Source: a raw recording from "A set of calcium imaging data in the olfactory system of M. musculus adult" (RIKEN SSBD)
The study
In vivo two-photon GCaMP imaging of living adult mice, recording sensory neurons, their axon terminals in glomeruli, and mitral/tufted cells. The collection compares activity during nasal airflow (natural breathing, artificial sniffing or continuous flow) and during odors at several dilutions.

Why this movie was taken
It is one of a series pairing two benzaldehyde/ethyl hexanoate mixtures with periodic or continuous airflow. Here the label gives 'BZehx' 1:10000 (proportions unknown) with continuous airflow instead of sniff pulses; the odor itself may be pulsed. The cells are olfactory bulb mitral/tufted cells, inferred to be dendrites in glomeruli; GCaMP variant not recorded. Both panels show the same 509 x 24 µm strip, 0.66 µm per pixel. Top: fluorescence (gray, fixed contrast, lightly smoothed). Bottom: dF/F against the 41-46 s mean, 4 µm blur: black no change, red +30%, yellow +80%, white +150% or more, blue -25%, cyan -50%. There are 188 frames, 0.106 s apart, each averaging 3 scans, covering 41.0-60.8 s of a 315 s recording. Odor times were not recorded; the first of six presentations is inferred, from other sampled trials, at about 48 s. No motion or bleaching correction. The excerpt was not chosen for its content and may be uneventful.

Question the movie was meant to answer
Does calcium signal in this strip change around the odor presentation under continuous airflow, and if so where, when and in which direction?

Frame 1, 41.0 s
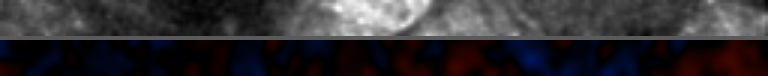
Mitral and tufted cells, the output neurons of the olfactory bulb, probably contribute most of the signal here through dendritic tufts packed into glomeruli. Each glomerulus pools axons from sensory neurons carrying one receptor type. Those axons release glutamate onto the tufts, while periglomerular and other interneurons inhibit them, so an odor can raise calcium in one glomerulus and lower it in a neighbor. GCaMP reports the calcium that enters with depolarization and spiking. Normally each inhalation delivers odor in a pulse and paces these cells; continuous airflow removes that rhythm, and it also presses on the epithelium, where many sensory neurons are known to be mechanosensitive. The experiment asks what benzaldehyde and ethyl hexanoate evoke against that steady drive.

For now the tissue is in its pre-odor state. One sharply bounded bright domain near the middle and a dimmer one at one end are probably glomerular neuropil, separated by darker tissue; brightness mixes GCaMP expression, resting calcium and focus, so it does not rank activity. Departures from baseline are weak and patchy. The dimmer end domain sits slightly above its mean, which could be spontaneous activity or noise, since this frame belongs to its own baseline window.

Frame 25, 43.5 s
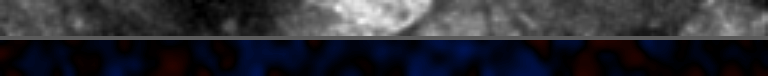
The neuropil beside the middle glomerular domain, probably a separate glomerulus, fires a brief spontaneous burst at 42.0-42.2 s, well before the inferred odor. Its calcium rises about 10% (15% in its strongest part) across roughly 50 µm, is back near baseline by 42.3 s and dips about 8% below its mean at 42.6 s. Tufts within one glomerulus share excitation and are electrically coupled, so they can fire together and give this outline. The middle domain beside it hardly changes and the tissue does not shift sideways, so movement is a weaker explanation, although a local change in depth remains possible.

A thin process, roughly 15 µm long, in the darker tissue between this neuropil and the end domain flickers on its own, about 6% above its mean at 41.4 s and 13% at 41.8 s, and returns to baseline within 0.2-0.3 s each time. It may be a single mitral or tufted dendrite or an interneuron branch firing, or a thin structure crossing the focal plane.

No sustained response is shared by the glomeruli. The end domain's elevation at 41.0 s reverses within 0.3 s, but its swings of 5-7% exceed those of quiet tissue, so they may be spontaneous input. The faint, broad dip at 43.5 s needs to persist before it suggests inhibition.

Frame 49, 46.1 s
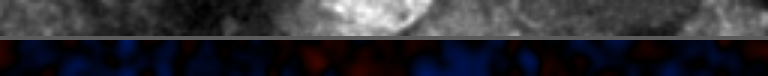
The mitral and tufted dendrites remain in their pre-odor state, with only weak local fluctuations and no lasting glomerular response to the continuous airflow. The broad dip at 43.5 s did not persist, so it gives no evidence of inhibition. Neuropil beside the middle glomerular domain rises about 5% at 44.2 s, is weakly raised again near 45.0 s and falls about 5% below its mean by 45.7 s. The dimmer end domain dips about 5% at 44.4 s, rises about 9% at 45.6 s and is back near baseline by 46.1 s. Both swing about twice as much as equally large areas elsewhere in the strip, so this looks more like spontaneous synaptic input to particular glomeruli than measurement noise.

A thin process, probably the one noted earlier, is slightly raised at 45.2 s and below its mean by 45.5 s, as the nearby neuropil also falls. A local change in depth could do this, but the end domain rises at the same time, so a uniform focus shift does not explain all three. The neuropil dip at 45.7 s is too brief to call suppression: it recovers by 45.9 s and only sags again, weakly, at 46.1 s.

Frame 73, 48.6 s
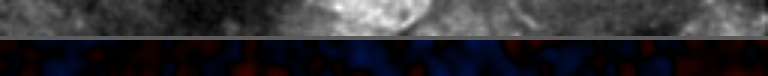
The neuropil beside the middle domain, probably a separate glomerulus, fires three brief bursts in about a second before any other region responds. It sits about 5% below its mean from 46.3 to 47.3 s, then rises to about +10% at 47.5 s, +9% at 47.8 s and +12% at 48.4 s, dropping back to or below baseline after each. The strongest reaches about +20% locally. Each lasts one to three frames, and the two later ones span about 60 µm and stop at the edge near the thin process, which stays slightly below its mean. Tufts within one glomerulus share excitation and are electrically coupled, so joint bursts would produce this outline. The middle domain also rises faintly each time, so a small contribution from depth change or spread of signal is possible.

This looks more like spontaneous shared activity than an odor response, since the same tissue burst at 42.1 s, and in the rat bulb spontaneous firing largely survives block of the sensory nerve [PMC3166066]. Such bursts also raise the baseline mean, so the dips here are probably quiet gaps rather than inhibition. By 48.6 s no sustained response has appeared, although the odor's timing is only inferred.

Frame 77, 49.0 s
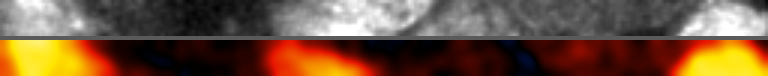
Three groups of mitral and tufted tufts, probably separate glomeruli, switch on within about 0.3 s, very likely the first odor response: in three other trials of this same strip the same regions switch on within about 0.2 s of this time. The end domain and a territory at the opposite end, unremarkable until now, are strongly active by 48.8 s, the latter already near +80% in its brightest part. The end domain reaches that level by 48.9 s. The flank of the middle domain starts only at 48.9 s and is still climbing. Receptors differ in affinity for the two odorants, so sensory axons probably reach drive threshold at different times; unequal local inhibition could add to the lag. Movement cannot easily explain such large, bounded, staggered rises.

Much of the bright middle domain stays near baseline behind a slanting border, so what I treated as one glomerulus probably includes at least two. Neuropil between the thin process and the end domain is among the first to respond, at about +15-25% by 48.8 s, and starts to fade by 49.0 s. Its early start fits an odor-driven onset burst that interneurons, or weaker sensory drive, keep small.

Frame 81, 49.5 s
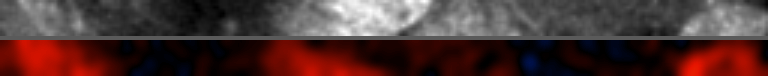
The three responding glomeruli are already switching off, so the mitral and tufted cells gave a brief burst rather than a sustained response, despite the continuous airflow. Dendritic calcium falls from about +80% in both end domains to roughly +20% by 49.5 s, starting slightly earlier in the one that was late to be noticed. The middle domain's flank holds its peak through 49.2 s, then joins the decline. Such speed suggests that spiking dropped sharply near 49.1 s and GCaMP is now following calcium clearance. A short odor pulse could end the drive; so could interneuron inhibition or fading sensory input, and without valve times these cannot be separated.

The neighboring glomerulus that burst before the odor rises by about 20% at 49.2 s, as the strong responders begin falling, and fades by 49.5 s. It again stops near the thin process. Alone this could be another spontaneous burst, but in three other trials of this strip the same neuropil also rises shortly after the strong responders, at 49.4-49.5 s. A weak, delayed odor response is therefore more likely, perhaps through a less sensitive receptor or slower local excitation.

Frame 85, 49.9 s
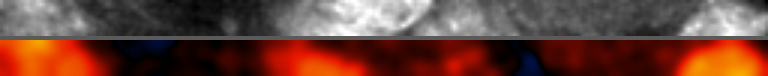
The mitral and tufted cells fire a second burst about 0.7 s after the first, so the response is a repeating wave. Both end glomeruli jump from about +20% to +45-60% within one frame at 49.6 s, peak near +75% at 49.7 s and are falling by 49.9 s. Neuropil between the thin process and the end domain joins at 49.6 s with about +30%, more than in the first burst, and is down to +10% by 49.9 s. The middle domain's flank again lags, peaking near 49.8 s, and its neighbor rises last.

This repeated order makes the neuropil's early burst and the neighbor's late rise more likely part of the odor response than spontaneous activity. Stable lags probably reflect each glomerulus's receptor sensitivity and local inhibition. The pacemaker is uncertain: pulsed odor, residual nasal air movement, or intrinsic excitation-inhibition cycles could each restart firing. In other trials of this strip two bursts appear at nearly the same time, about 0.74 s apart at the far end under continuous flow and 0.64 s apart under periodic flow. Free-running breathing, unlocked to the trial, would not repeat so closely, and the interval may follow the airflow. A single continuous odor step, passively adapting, would not restart firing.

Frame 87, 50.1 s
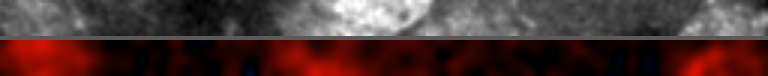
The mitral and tufted cells have probably stopped their second burst almost together, and GCaMP is now reporting calcium clearance. Dendritic calcium in the end domain falls from about +45% at 49.9 s to roughly +15% by 50.1 s. The opposite end and the middle domain's flank drop to around +15-20%, while the weaker neighbor returns nearly to baseline. Losing two thirds of the signal in about 0.2 s leaves little room for continued strong firing and suggests a fast GCaMP variant. The decline is shared by separate glomeruli and also followed the first burst, so a focus shift is not needed to explain it.

The end domain empties slightly unevenly: its outer part is near +11% while the side facing the darker neuropil is near +16%. Tufts there may stop firing a little later, or belong to another glomerulus. The dip beside the thin process disappears by 50.1 s, so it is not sustained inhibition. If a regular pacemaker drives the 0.7 s cycle, another burst should begin near 50.3 s.

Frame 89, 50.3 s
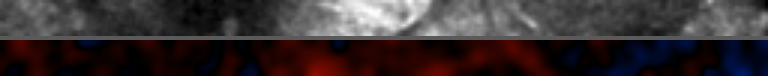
The mitral and tufted cells are in the trough after the second burst, with little sign of continued strong firing at either end. Calcium in the opposite-end glomerulus drains from about +20% to within roughly 3% of baseline by 50.3 s. The end domain loses its last signal on the side facing the darker neuropil, and its outer part slips slightly below baseline, as does part of that neuropil. Interneurons recruited by the burst could be suppressing resting activity there, but one faint frame cannot establish inhibition.

The middle domain's flank empties slightly later, still near +7% overall, consistent with its later peaks and perhaps some residual firing. Its weaker neighbor stays at about +5-6% as the thin process, which also looks sharper, rises to a similar level. A slight focus shift could therefore explain part of this pattern. No third burst has begun, although a regular pacemaker would start one about now.

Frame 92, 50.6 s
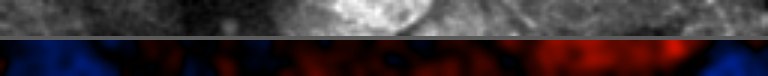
The neuropil between the thin process and the end domain fires alone while the strong responders at both ends fall quiet, so the third cycle does not repeat the first two. This neuropil is slightly below baseline at 50.4 s, turns weakly positive at 50.5 s and reaches about +12% (up to +20% in its strongest parts) by 50.6 s across roughly 100 µm. It stops sharply at both borders, so it is probably a separate glomerulus with its own drive. Its onset comes about 1 s after its last, later than the 50.3 s expected of a regular pacemaker.

Calcium in the end domain sinks to about 10% below baseline at 50.5 s and starts to recover by 50.6 s, as the opposite end falls about 6% below. The opposite end shows a similar dip in three other trials of this strip, which favors true suppression there over the focus shift I suspected. Interneurons recruited by the bursts could be silencing resting firing, but spike afterhyperpolarization or adapted sensory drive would look similar. The weaker neighbor beside the middle domain peaks faintly, near +9% at 50.4 s, then fades.

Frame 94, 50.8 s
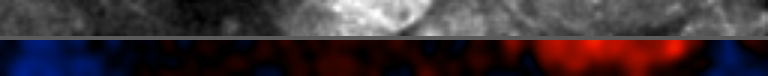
The neuropil between the thin process and the end domain is still firing, and this third activation is slower than its first two. Its calcium climbs from about +12% at 50.6 s to +15% at 50.7 s and +16% at 50.8 s, reaching about +25% in its strongest parts. Its earlier bursts had largely faded within about 0.3-0.4 s, so its mitral and tufted tufts are probably receiving longer drive or less inhibition. One guess is that silence in the end domain relieves lateral inhibition on this glomerulus; slower sensory input would look similar.

Both end glomeruli stay below baseline. The opposite end deepens from about -6% to -8%, while the end domain's dip narrows to about -4% by 50.8 s, perhaps an early recovery. Bounded, opposite changes in adjoining tissue lasting several frames argue against bleaching or a uniform focus shift. Neither end has started a third burst, which further weakens the idea of one regular pacemaker shared by all these glomeruli.

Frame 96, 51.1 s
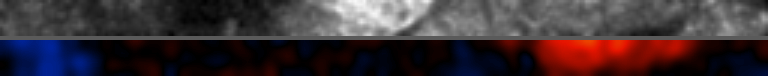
The neuropil between the thin process and the end domain keeps firing, so its mitral and tufted tufts have moved from brief bursts to sustained activity. Its calcium does not dip and reaches about +18%, or just over +30% in its strongest part, by 51.1 s, about half a second after this activation began. Because its earlier bursts largely cleared within 0.3-0.4 s, this signal must be refilled by continuing spikes or synaptic drive rather than lingering in GCaMP.

The end domain's dip shrinks to nearly baseline, while the far glomerulus stays around 9% below. Their suppression therefore ends on separate schedules, suggesting local inhibition or separate sensory inputs rather than one global cause. The neuropil does not weaken as the end domain recovers, which gives my disinhibition guess little support, though a return to resting calcium may be too weak to restore lateral inhibition. The neighbor beside the middle domain dips faintly, too little to call suppression.

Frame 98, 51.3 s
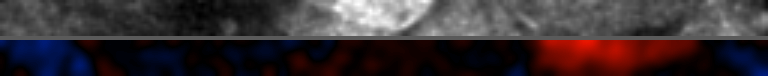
The glomerulus between the thin process and the end domain keeps firing, but its drive is probably easing. Average calcium in its tufts slips from about +18% at 51.1 s to +14% by 51.3 s, with its borders unchanged. When the second burst stopped, the end domain lost most of its signal in 0.2-0.3 s, so this shallower loss implies that spiking has slowed rather than ended. Adapting sensory input or growing local inhibition could do this.

The far glomerulus is still about 5% below baseline, up from 9%, some 0.7 s into its dip and 1.4 s after it last fired strongly. That is long for a spike afterhyperpolarization, which makes lingering inhibition or reduced sensory drive more likely, although the dip is now shrinking. The end domain is near baseline at 51.2 s, then part of it dips faintly at 51.3 s, so its recovery is not secure. Neither end has fired a third burst, so the responses to this presumed odor remain opposite in sign across glomeruli.

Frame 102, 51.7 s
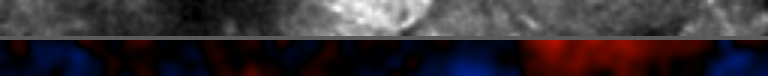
The glomerulus between the thin process and the end domain declines slowly toward a lower level. Its tufts average about +13% at 51.4 s and +10% at 51.7 s, over a second into this activation, so spiking has slowed as suggested at 51.3 s but something still refills the calcium. Slow sensory input or recurrent excitation among its tufts could sustain it.

On the other side of the thin process, the weaker neighbor beside the middle domain drops from near baseline at 51.3 s to about 5% below by 51.4 s and stays low in every frame to 51.7 s. Lateral inhibition from the active glomerulus could do this, but that glomerulus had already been firing for about 0.8 s. This neighbor also dipped by as much before the odor, so a pause in its spontaneous firing is equally plausible.

The far glomerulus continues to recover, to about 3% below baseline. The end domain stays 1-4% below, nearest baseline at 51.5 s, so its resting activity is still unsettled. Neither has begun a third burst.

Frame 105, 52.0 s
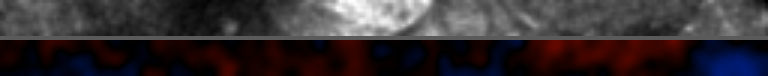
The glomerulus between the thin process and the end domain is losing most of its sustained activity. Its tufts briefly recover to about +13% at 51.8 s, then lose calcium to roughly +6% by 52.0 s, about 1.5 s after this activation began. Waning sensory drive or accumulated local inhibition could explain the decline, which is slower than the collapse after the second burst.

The weaker neighbor beside the middle domain rebounds from about 5% below baseline to 4-6% above it at 51.8-51.9 s, then slips back. It rises just as the active glomerulus strengthens, which weakens my suggestion of lateral inhibition between them and favors a pause in spontaneous firing.

The two end glomeruli now part ways: the far one returns to baseline by 52.0 s, while the end domain deepens to about 7% below. Their suppression is therefore probably set locally, through separate sensory inputs or interneuron circuits. Neither fires a third burst.

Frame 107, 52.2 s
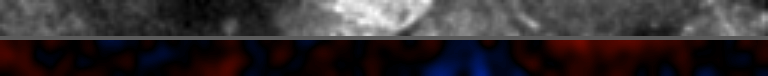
The end glomerulus is regaining its resting calcium for now. Its tufts climb from about 7% below baseline to near zero within 0.2 s. The far glomerulus also stays near baseline, with only its outer edge faintly raised. Inhibition has probably eased at both ends, or resting sensory drive has returned, but neither starts a third burst.

The glomerulus between the thin process and the end domain is left with about +4-5%, falling only slightly from the +6% at 52.0 s. Its strong activity is over, but a weak residual drive probably still refills its calcium.

The neighbor beside the middle domain dips again, to about 2-4% below baseline at 52.1-52.2 s, while this active glomerulus hardly changes. That further weakens lateral inhibition between them and fits on-off spontaneous firing, as its bursts and dips before the odor suggested.

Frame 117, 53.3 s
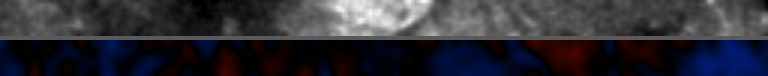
The glomerulus between the thin process and the end domain is slowly losing its last activity. Its mitral and tufted tufts average only about +4% through 52.8 s, then fall to about +1% by 53.0 s. At 53.3 s a faint signal remains on the side next to the thin process. Its drive is probably waning, with at most some tufts still firing about 2.7 s after this activation began.

The end domain sinks again to about 5% below baseline at 52.4-52.7 s, recovers at 52.9-53.0 s, then falls to around -9% by 53.3 s, nearly as deep as just after the bursts. Its resting activity is repeatedly reduced. Recoveries near 51.5, 52.2 and 53.0 s hint at a residual rhythm, but this domain also swung by 5-7% before the odor, so irregular spontaneous input is enough to explain them, and the thin process also blurs and sharpens, so slight movement could contribute.

The far glomerulus shows no lasting change, and the middle domain's neighbor keeps alternating weakly. Neither end starts a third burst.

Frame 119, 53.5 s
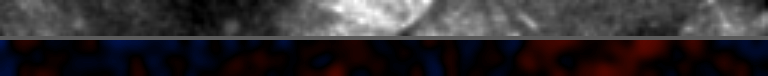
The glomerulus between the thin process and the end domain is close to its resting state. Its tufts average about +1% at 53.3-53.4 s and +3% at 53.5 s, spread across most of its width. The one-sided signal at 53.3 s was therefore transient, and at most a very low, fluctuating drive still reaches these tufts nearly 3 s after this activation began.

The end domain climbs from about 9% below baseline to zero, almost all of it after 53.4 s, and the middle domain's neighbor recovers from 4% below in the same step. Such a joint rise could reflect shared input or release from inhibition. Slight movement is also possible, though the thin process already sharpens at 53.4 s, while the end domain is still low. This recovery comes only about 0.5 s after the one at 53.0 s, against 0.7-0.8 s before, so evidence for a regular rhythm weakens. Neither end starts a third burst.

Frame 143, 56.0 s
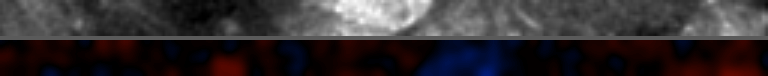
The odor-evoked activity has mostly run down, and these glomeruli are probably returning to resting, spontaneous firing. The glomerulus between the thin process and the end domain keeps a faint trace, about 2% above baseline on average and 4% at 54.2 s, mainly beside that process. It is back near baseline by 56.0 s, some 5.4 s after this activation began. Its sensory drive has probably adapted or ended.

The end domain stays 0-5% below baseline through 55.5 s, touches zero at 55.6-55.7 s and is about 4% above by 56.0 s. Its reduced resting activity seems to be lifting, though a rise this small cannot show rebound firing. The middle domain's neighbor fires no burst in this interval. It sits 5-7% below its mean near 53.9-54.3 and 55.4-56.0 s and reaches baseline only around 54.6 s, so it is in a quiet spell like those before the odor.

A small round structure, perhaps a juxtaglomerular cell body, stays about 3-5% above its mean with brighter moments at 54.0 and 56.0 s, suggesting a raised resting level, intermittent firing or a focus change. The thin process flashes by about 15% at 54.2 and again at 55.6 s, each for two or three frames, while the neighbor is low. Brief firing or a thin structure crossing the focal plane would look alike.

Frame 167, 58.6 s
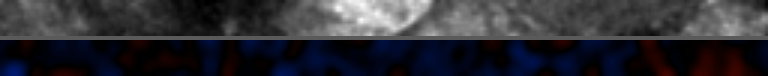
The neighbor beside the middle domain breaks its quiet spell with a single strong burst at 56.7 s, while the other glomeruli rest. Its tufts rise from about +4% at 56.6 s to +17% (near +28% in the strongest part), hold about +11% in the next frame and are at baseline by 56.9 s, across roughly 60 µm. Neither end nor the glomerulus beyond the thin process joins, so this is probably spontaneous shared firing like its pre-odor bursts, not a further odor response about 8 s after the first. The thin process is about 10% below its mean as this burst ends; movement could add a little, but the burst is much larger than any change in the sharply textured middle domain.

The neighbor then sinks about 10% below its mean by 57.7-57.8 s and recovers, slightly positive, at 58.3 s, which fits on-off spontaneous firing. Its lowest point coincides with faint dips across much of the strip, so a shared lull or slight movement may contribute.

The glomerulus between the thin process and the end domain stays at or slightly below baseline, so its long activation has ended. The end domain loses its small rise by 56.4 s, which argues against lasting rebound firing. The small round structure stays 3-5% above its mean, suggesting a raised resting level or focus drift.

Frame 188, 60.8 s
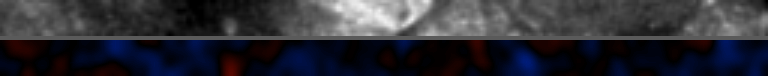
The glomeruli stay in weak, unsynchronized resting activity to the end of the excerpt, and neither end fires again. The end domain slips to about 4% below baseline at 59.0 s, rises about 3% at 60.1 s and is again about 4% below by 60.8 s, changes no larger than its pre-odor swings. The middle domain's neighbor still alternates, lowest at about 7-8% below its mean near 58.7, 59.4 and 60.4 s and at baseline at 58.9-59.0 s. It fires no burst here, and its average of about -3% resembles its quiet second before the pre-odor bursts, so lasting suppression is not shown. The small round structure remains about 4-5% above its earlier mean, which favors slow focus drift or a higher resting calcium level over brief firing.

Under continuous airflow, then, the presumed odor evoked two brief bursts in three territories from about 48.8 s, with smaller ones in two more, followed by reduced calcium at both ends and a slower activation beside the end domain. These opposite signs probably reflect different receptor inputs and local inhibition. In other trials of this strip the paired bursts and the far end's dip recur, but each condition was seen once, without valve times.

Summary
Mitral and tufted cells sample receptor-specific sensory input through tufts in glomeruli, where interneurons can restrain them; GCaMP reports the resulting dendritic calcium. From 41 to 48.6 s activity was weak and local, apart from brief bursts of 10-12% in the middle domain's neighbor at 42.1, 47.5, 47.8 and 48.4 s. Near 48.8 s both end glomeruli rose to about +80%, and the middle domain's flank followed about 0.15 s later. All fell to about +15-20% by 49.5 s, fired again from 49.6 s and were nearly quiet by 50.3 s. Both ends then sank about 10% below baseline. The far end recovered by about 52 s, while the other dipped repeatedly, by 5-9%, until about 55.5 s. Meanwhile, neuropil between the thin process and the end domain, probably a separate glomerulus, joined both bursts briefly, then activated slowly from 50.5 s. It averaged +18% (just over +30% in its strongest part) at 51.1 s, was near +5% by 52.2 s and faded by 56.0 s. The neighbor burst once more, alone, at 56.7 s. Receptor affinity and local inhibition probably set these differences.

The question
Yes for where, when and in which direction; the cause is probable rather than proven. Both end glomeruli and the middle domain's flank rise at 48.8-49.0 s and again at 49.6-49.8 s. The neuropil beside the end domain rises with the first of them, and the middle domain's neighbor about 0.25 s later. By 50.8 s both ends are below baseline while the glomerulus beside the thin process is active; at 52.2 s only a weak remnant is left. Much of the bright middle domain hardly responds. Size, sharp borders, staggered timing and the lack of sideways shift argue against movement for the main rises. Three other trials of this strip, two with periodic airflow, show the same pair of bursts starting within about 0.2 s of these, which makes an odor response very likely. The bursts therefore do not need continuous flow. In both mixtures the slow activation beside the end domain is larger under continuous flow (about +11-16% against +2-3% at 50.6-51.3 s), but with one trial per condition, slightly different focus and no valve times, airflow record or blank trial, an effect of flow is only suggested.

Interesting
1. The bursts repeat after about 0.7 s with similar lags between glomeruli, then stop. Odor pulsing, nasal air movement or circuit rebound could pace them. The same pair appears in every trial seen, about 0.74 s apart at the far end under continuous and 0.64 s under periodic flow, so free-running breathing is unlikely. I am confident of two bursts, but not of their cause. Recording nasal pressure and odor concentration across trials would separate these.

2. The glomerulus beside the thin process changes from brief bursts to activity lasting seconds, while both ends fall below baseline. Slow sensory input, recurrent excitation or altered inhibition could cause this. The opposite signs are clear, and the far end's dip recurs in the other trials; the mechanism is a guess, and disinhibition gained little support. Imaging sensory terminals alongside the tufts, then blocking GABA receptors locally, would test it.

3. The middle domain's neighbor bursts together across about 50-60 µm, at least four times before the presumed odor and again at 56.7 s, with similar spontaneous bursts in the other trials. Electrically coupled tufts might share spontaneous firing, which in the rat bulb does not depend mainly on the sensory nerve [PMC3166066]. I am fairly confident the bursts are real, less so of their cause. Odor-free recordings with a calcium-insensitive reference label, then gap-junction block or connexin 36 loss, would test this.

